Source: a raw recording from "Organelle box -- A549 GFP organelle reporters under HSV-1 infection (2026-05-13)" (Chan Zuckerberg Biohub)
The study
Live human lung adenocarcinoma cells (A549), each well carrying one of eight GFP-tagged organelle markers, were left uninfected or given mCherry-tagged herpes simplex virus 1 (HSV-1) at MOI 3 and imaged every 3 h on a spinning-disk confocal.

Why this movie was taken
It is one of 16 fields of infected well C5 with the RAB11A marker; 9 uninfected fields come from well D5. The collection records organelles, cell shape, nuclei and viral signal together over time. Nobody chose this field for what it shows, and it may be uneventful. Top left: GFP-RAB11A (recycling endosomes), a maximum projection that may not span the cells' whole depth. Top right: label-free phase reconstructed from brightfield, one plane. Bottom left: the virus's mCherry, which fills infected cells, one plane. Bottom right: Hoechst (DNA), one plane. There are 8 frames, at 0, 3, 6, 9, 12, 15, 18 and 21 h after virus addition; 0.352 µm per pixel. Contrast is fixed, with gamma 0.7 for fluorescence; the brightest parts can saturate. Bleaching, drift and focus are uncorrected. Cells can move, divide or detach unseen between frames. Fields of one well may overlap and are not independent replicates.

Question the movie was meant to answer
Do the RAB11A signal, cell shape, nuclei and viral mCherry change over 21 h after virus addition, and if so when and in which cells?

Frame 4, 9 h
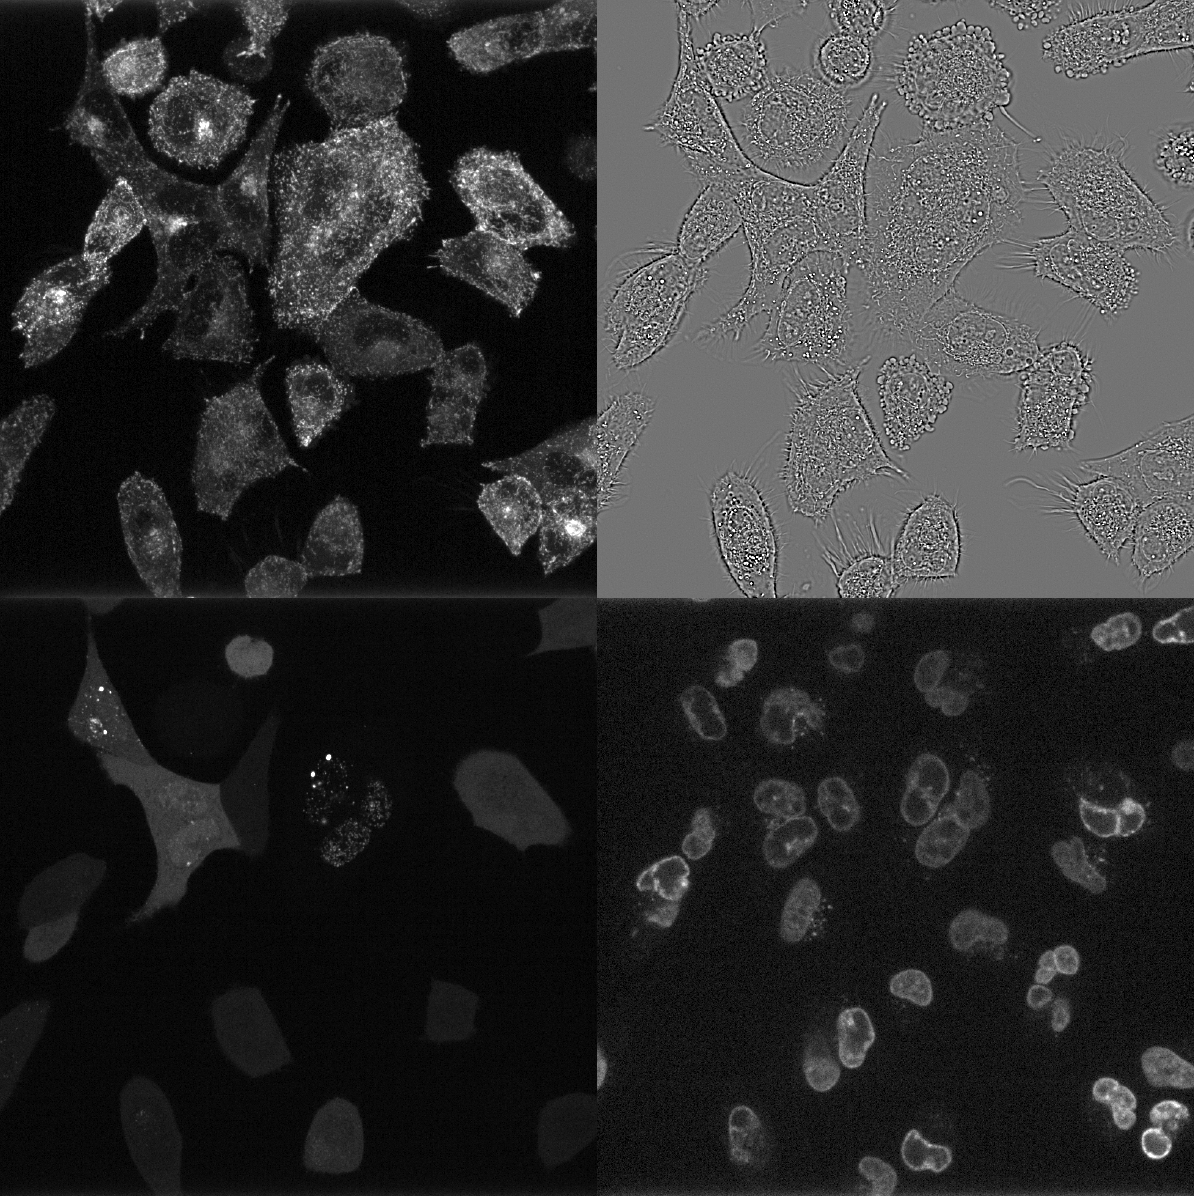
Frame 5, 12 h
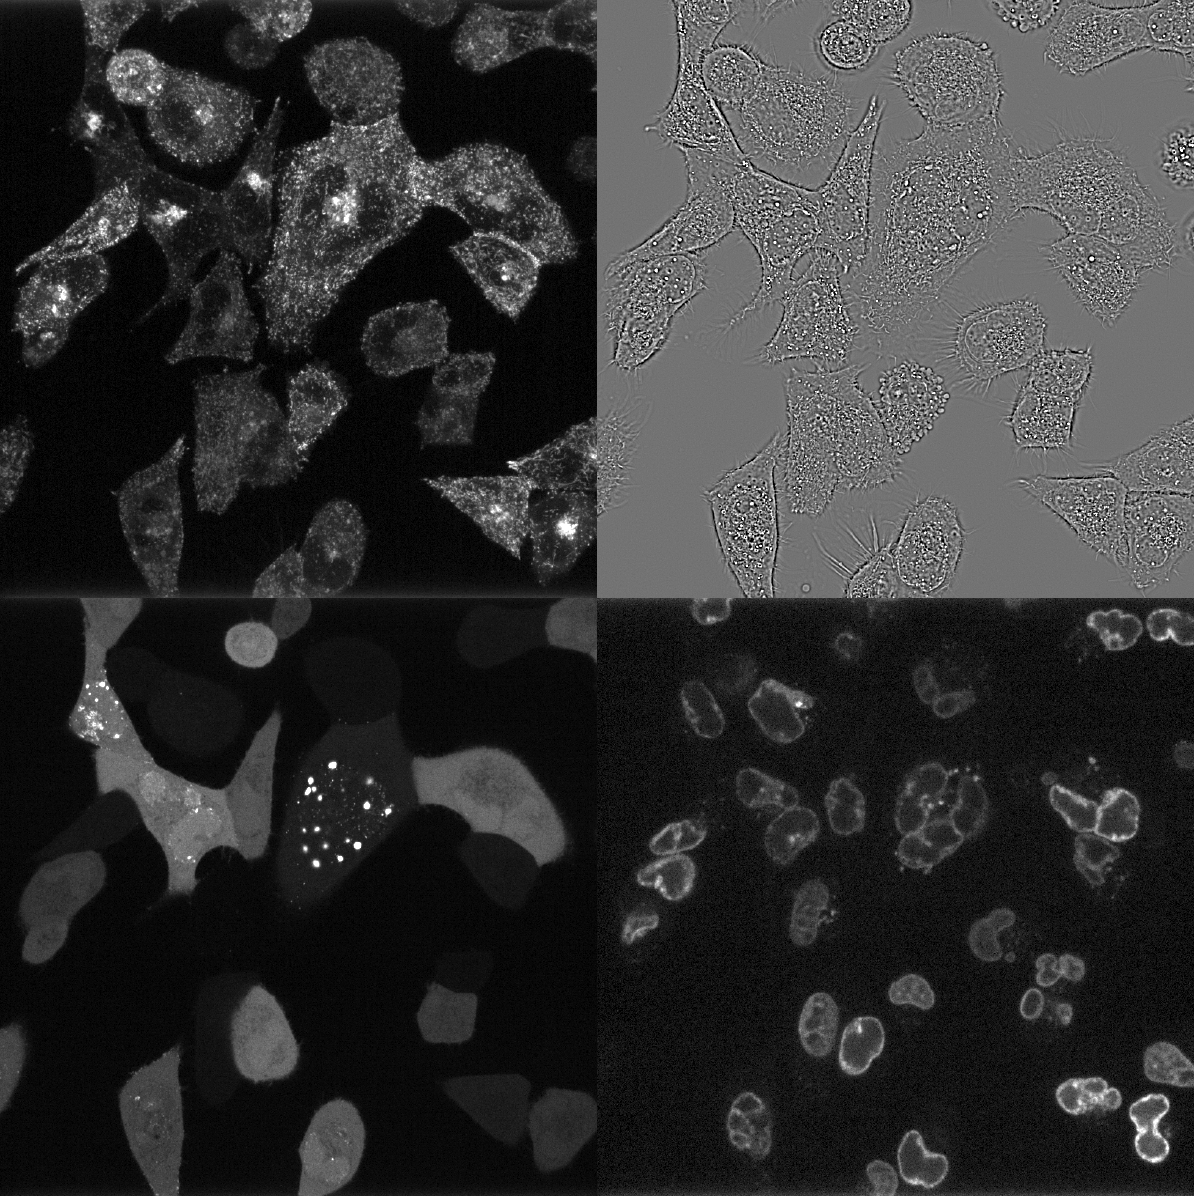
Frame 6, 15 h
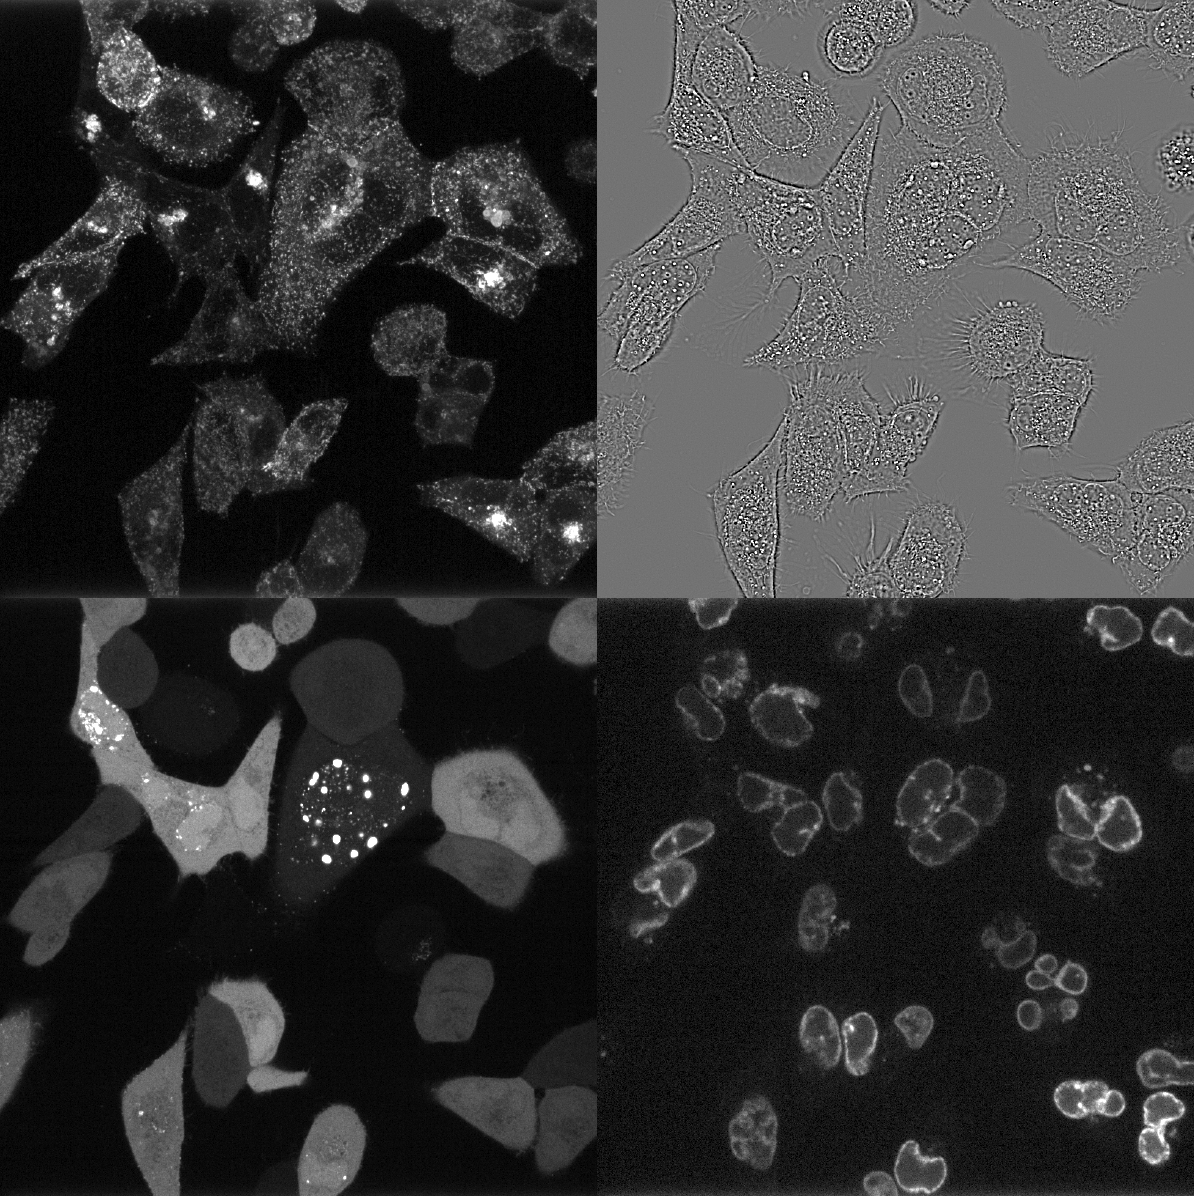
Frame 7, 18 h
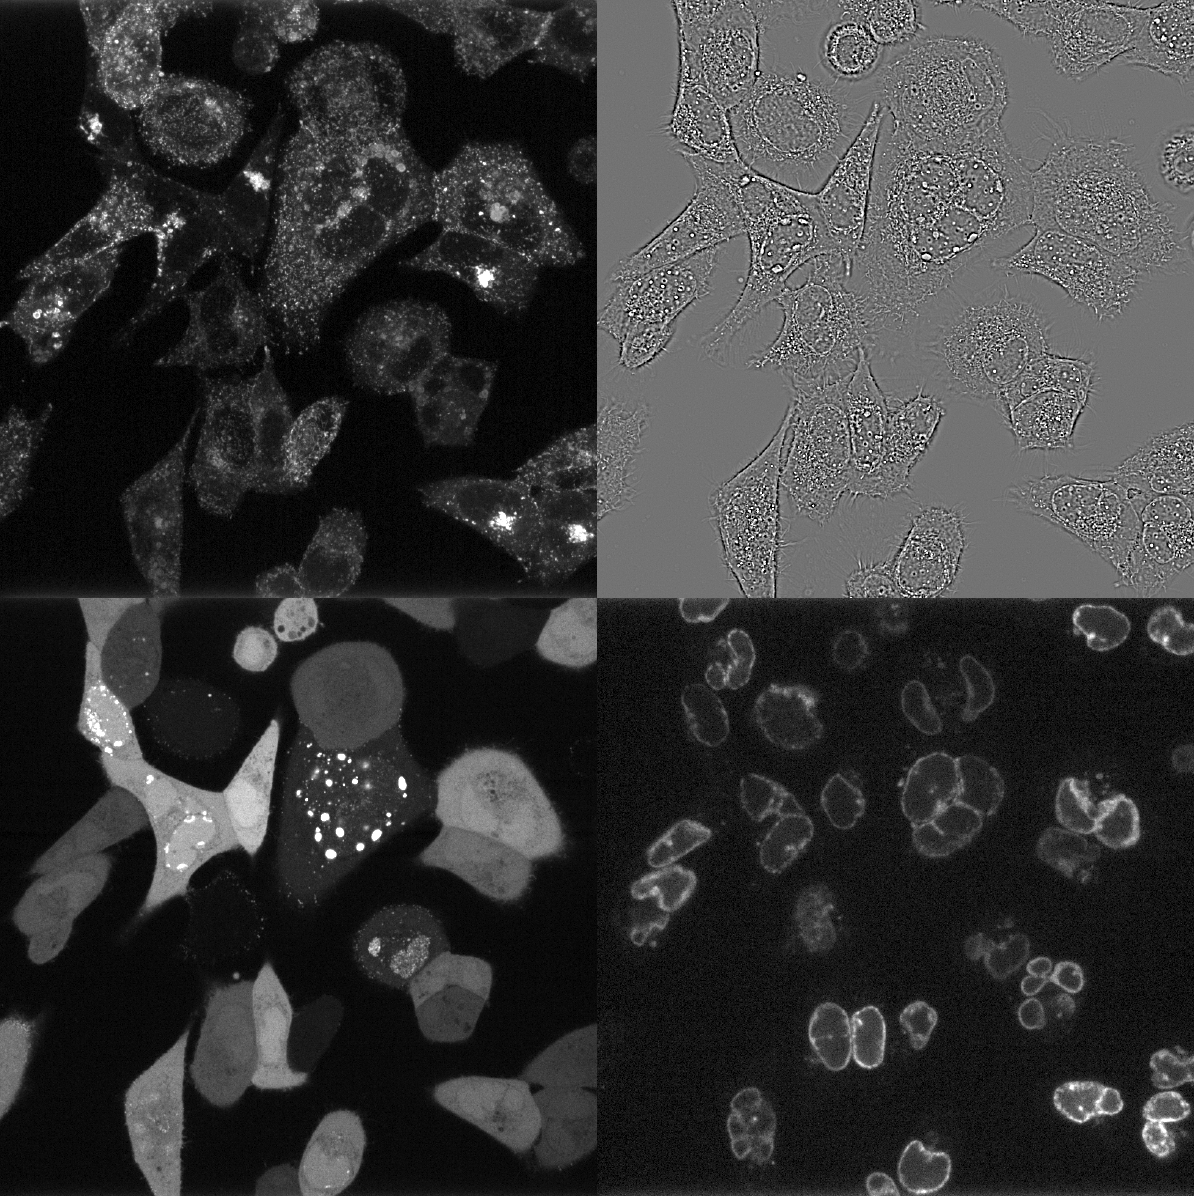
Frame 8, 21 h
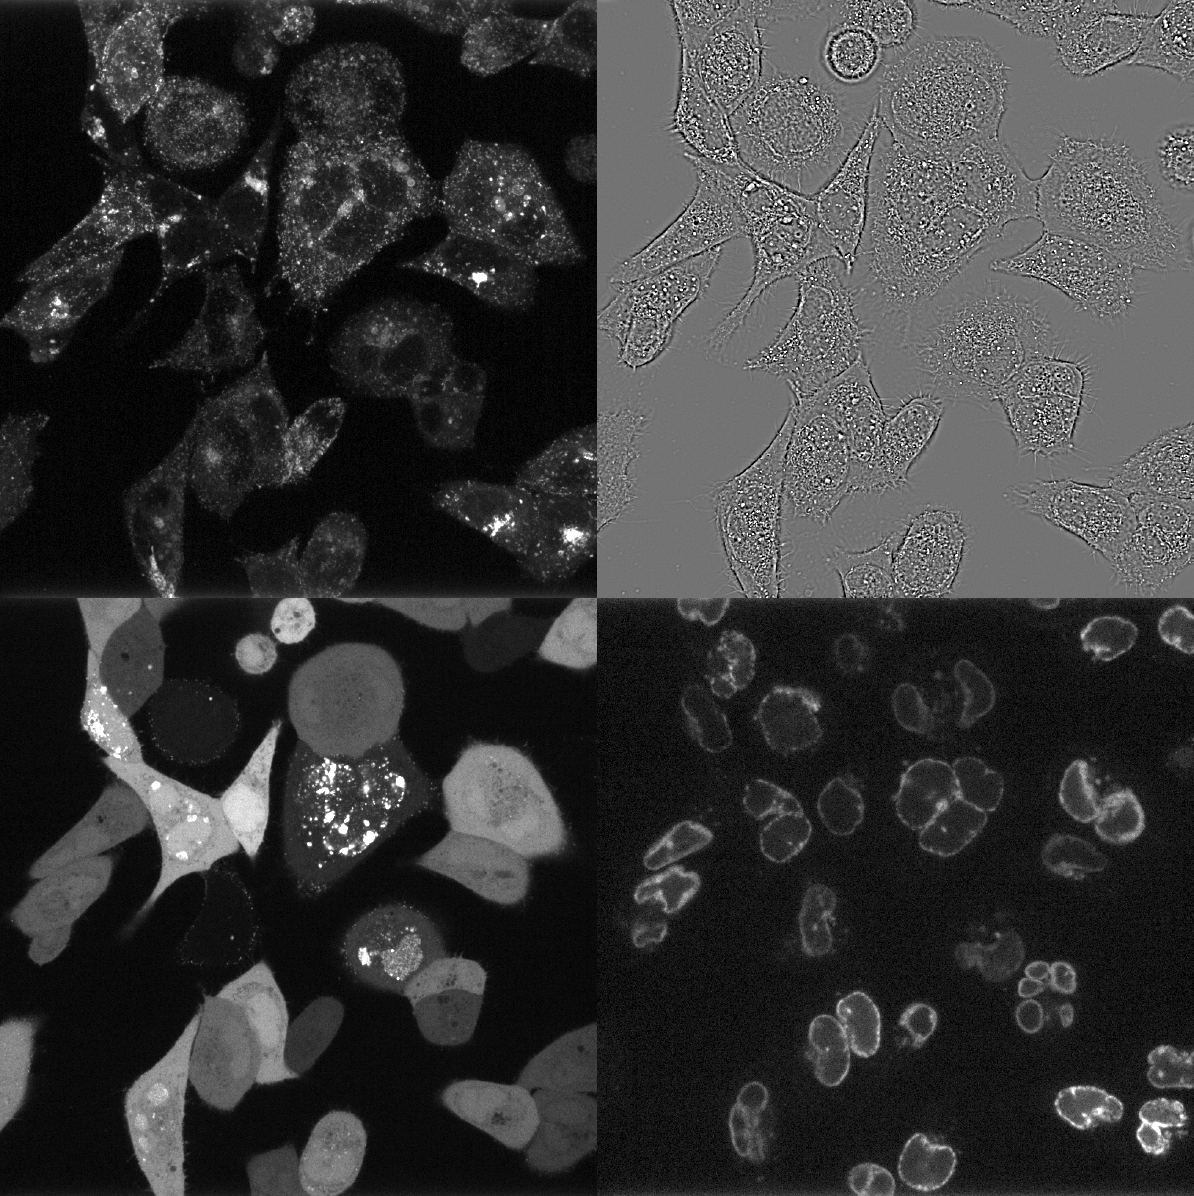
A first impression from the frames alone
Nearly dark cells become ringed by mCherry puncta without filling with reporter. Seen: puncta begin at the margins at 15 h, ring both cells at 18 h and persist at 21 h with little cytoplasmic rise. The upper cell already has a Hoechst-rimmed, cleared nucleus by 12 h. Inference: either virus from neighbours sticks to these cells without starting visible expression, perhaps because an earlier infection blocks it, or these cells export labelled particles while making little soluble reporter. Either would break the link between reporter brightness and infection. Puncta may simply be easier to see on dark cells.

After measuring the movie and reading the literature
Virus-coloured dots collect around some dim cells
Between 12 and 21 hours after herpes virus was added, 4 of 15 measurable dim cells in one well had become densely edged with small red dots, possibly virus particles shed by brighter neighbours, though the dots' identity and source were not tested.

In HSV-1 infection, reporter brightness is often read as the degree of infection. The first reader noticed two nearly dark A549 cells that gained a rim of mCherry dots. What is missing comes first: no stain identifies the dots, the construct is unknown, and 3 h spacing hides arrivals. Two available tests of arrival from neighbours were null: dots are no nearer bright cells than the rest of the rim, and rim density over 15 dim cells does not significantly follow bright surroundings.

The dots themselves are real. In both cells they rise from 0-2 up to 9 h, to 4-5 at 12 h, 15-19 at 15 h and 48-54 at 21 h, concentrated in the outer few micrometres. Two uninfected fields show at most one per field at 18-21 h, with every planted spot found. The mCherry image is one plane, so projection cannot have made them, though one plane could make a whole-surface coat look like a ring.

The two cells differ. The upper one fills weakly from 9 h, then nearly plateaus, with a hollow, rimmed nucleus by 12 h. The lower barely rises above nearby gaps, and its nucleus looks clearly remodelled only at 21 h, after its ring.

The pattern is a minority one. Of 15 measurable dim cells in four fields of one well, 4 had at least 20 rim dots and 9 had 0-5. Dense rings recur in one of three further fields. There, the right cell of a touching pair remodels first, plateaus and is edged with dots while its partner climbs from 10 to 164 units. Dimness alone does not make a ring. In the brightest cells planted spots were lost, so rings there are unknown and restriction to dark cells is not shown.

Particles or vesicles from bright neighbours sticking to some cells remains the leading inference, at about even odds. It rests on timing and on one cell ringed before clear signs of its own replication. Published low progeny output below a late-protein threshold supports it indirectly. Own particles at the edge is a serious rival, helped by nearly empty glass and the null proximity tests.

HSV-1 particles gathering at the periphery and passing to neighbours is published (PMC10883806), as is second-round virus held at the boundary of infected cells (PMC9241892). What is left is a few unstaged examples. Capsid and envelope staining before permeabilisation, with minute-scale imaging, would decide.

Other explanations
1. The cell's own particles gathering at its edge (about 30%). For: main upper and C5_3 pairR remodel their nuclei 3-6 h before dense rings; HSV-1 accumulates at cell margins (PMC10883806); glass is nearly clean and neighbour proximity gives no signal. Against: lower cell's nucleus and soluble signal lag its ring; published late-protein threshold; other3 dim305 has a remodelled nucleus and 0 dots.

2. Debris, exosomes or mCherry aggregates, not virus (about 15%). For: mCherry is described only as filling cells; nothing marks virions. Against: small, fairly uniform dots. Not excluded.

3. Only easier to see on dark cells (about 4% as the whole story). For: recovery collapses in the brightest cells; net border peak rates are similar across brightness classes; rim density does not significantly fall with soluble level (Spearman -0.32, p 0.25). Against: 9 of 15 sensitive dim cells have 0-5 dots. Rings hidden on bright cells remain likely, so restriction to dark cells is not shown.

4. RAB11 vesicles or GFP bleed-through (<1%): RAB11 at dots exceeded band controls at p<0.05 in 2 of 6 uncorrected tests (0.006, 0.048; others 0.057-0.24), but uninfected RAB11 cells show no dots. Overlap with RAB11 itself is undecided.

5. Noise or processing (<1%): mCherry is one plane, not a projection or average. Gamma and high gain make dots conspicuous but cannot create them, as identical processing leaves controls clean. One plane can make a whole-surface coat look like a ring.

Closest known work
Nearest: PMC10883806 (opened at passages). HSV-1 with gM-pHluorin and mRFP-VP26: particles accumulate over time at the cell periphery and contacts, and a cluster passes to an uninfected cell that becomes infected about 4 h later. Same: peripheral puncta, transfer. Differs: capsid-tagged virus, mainly Vero cells in passages read, no link to low reporter.

PMC9241892 (opened at passages): second-round PRV and HSV-1 particles are retained at the boundary of already infected cells, more strongly for PRV; HSV-1 exclusion is read as post-entry. Differs: virus added deliberately.

PMC4810564 (opened at passages): HSV-1 and PRV exclusion by about 2 h in most cells; reporter readout, no rim puncta.

PMC12153267 (opened at passages): little infectious progeny below a late-protein threshold; no surface particles in passages read.

PMC9612286 and PMC8473078 (not opened; abstracts): heparan sulfate removal aids HSV-1 release; a lead only.

Left as new: a few unstaged examples in A549 cells of dim cells gaining rims of dots.

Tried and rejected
Border puncta by brightness class: many negative peaks from filopodia and texture, no evidence of selectivity for dark cells. Angular bias and distance to bright neighbours: no consistent bias; masks imperfect at 15-18 h. Rim density against soluble level (rho -0.32, p 0.25) and bright surroundings (rho 0.44, p 0.10), N=15 hand-picked, non-independent cells: neither significant. RAB11 overlap: 2 of 6 uncorrected tests below 0.05. Rim rates per µm: free-rim length came out as 0, so raw counts and per-pixel densities only. The nuclear index failed for the upper cell after 9 h, and other2 tracks may mix neighbouring nuclei; those nuclear states rest on images.

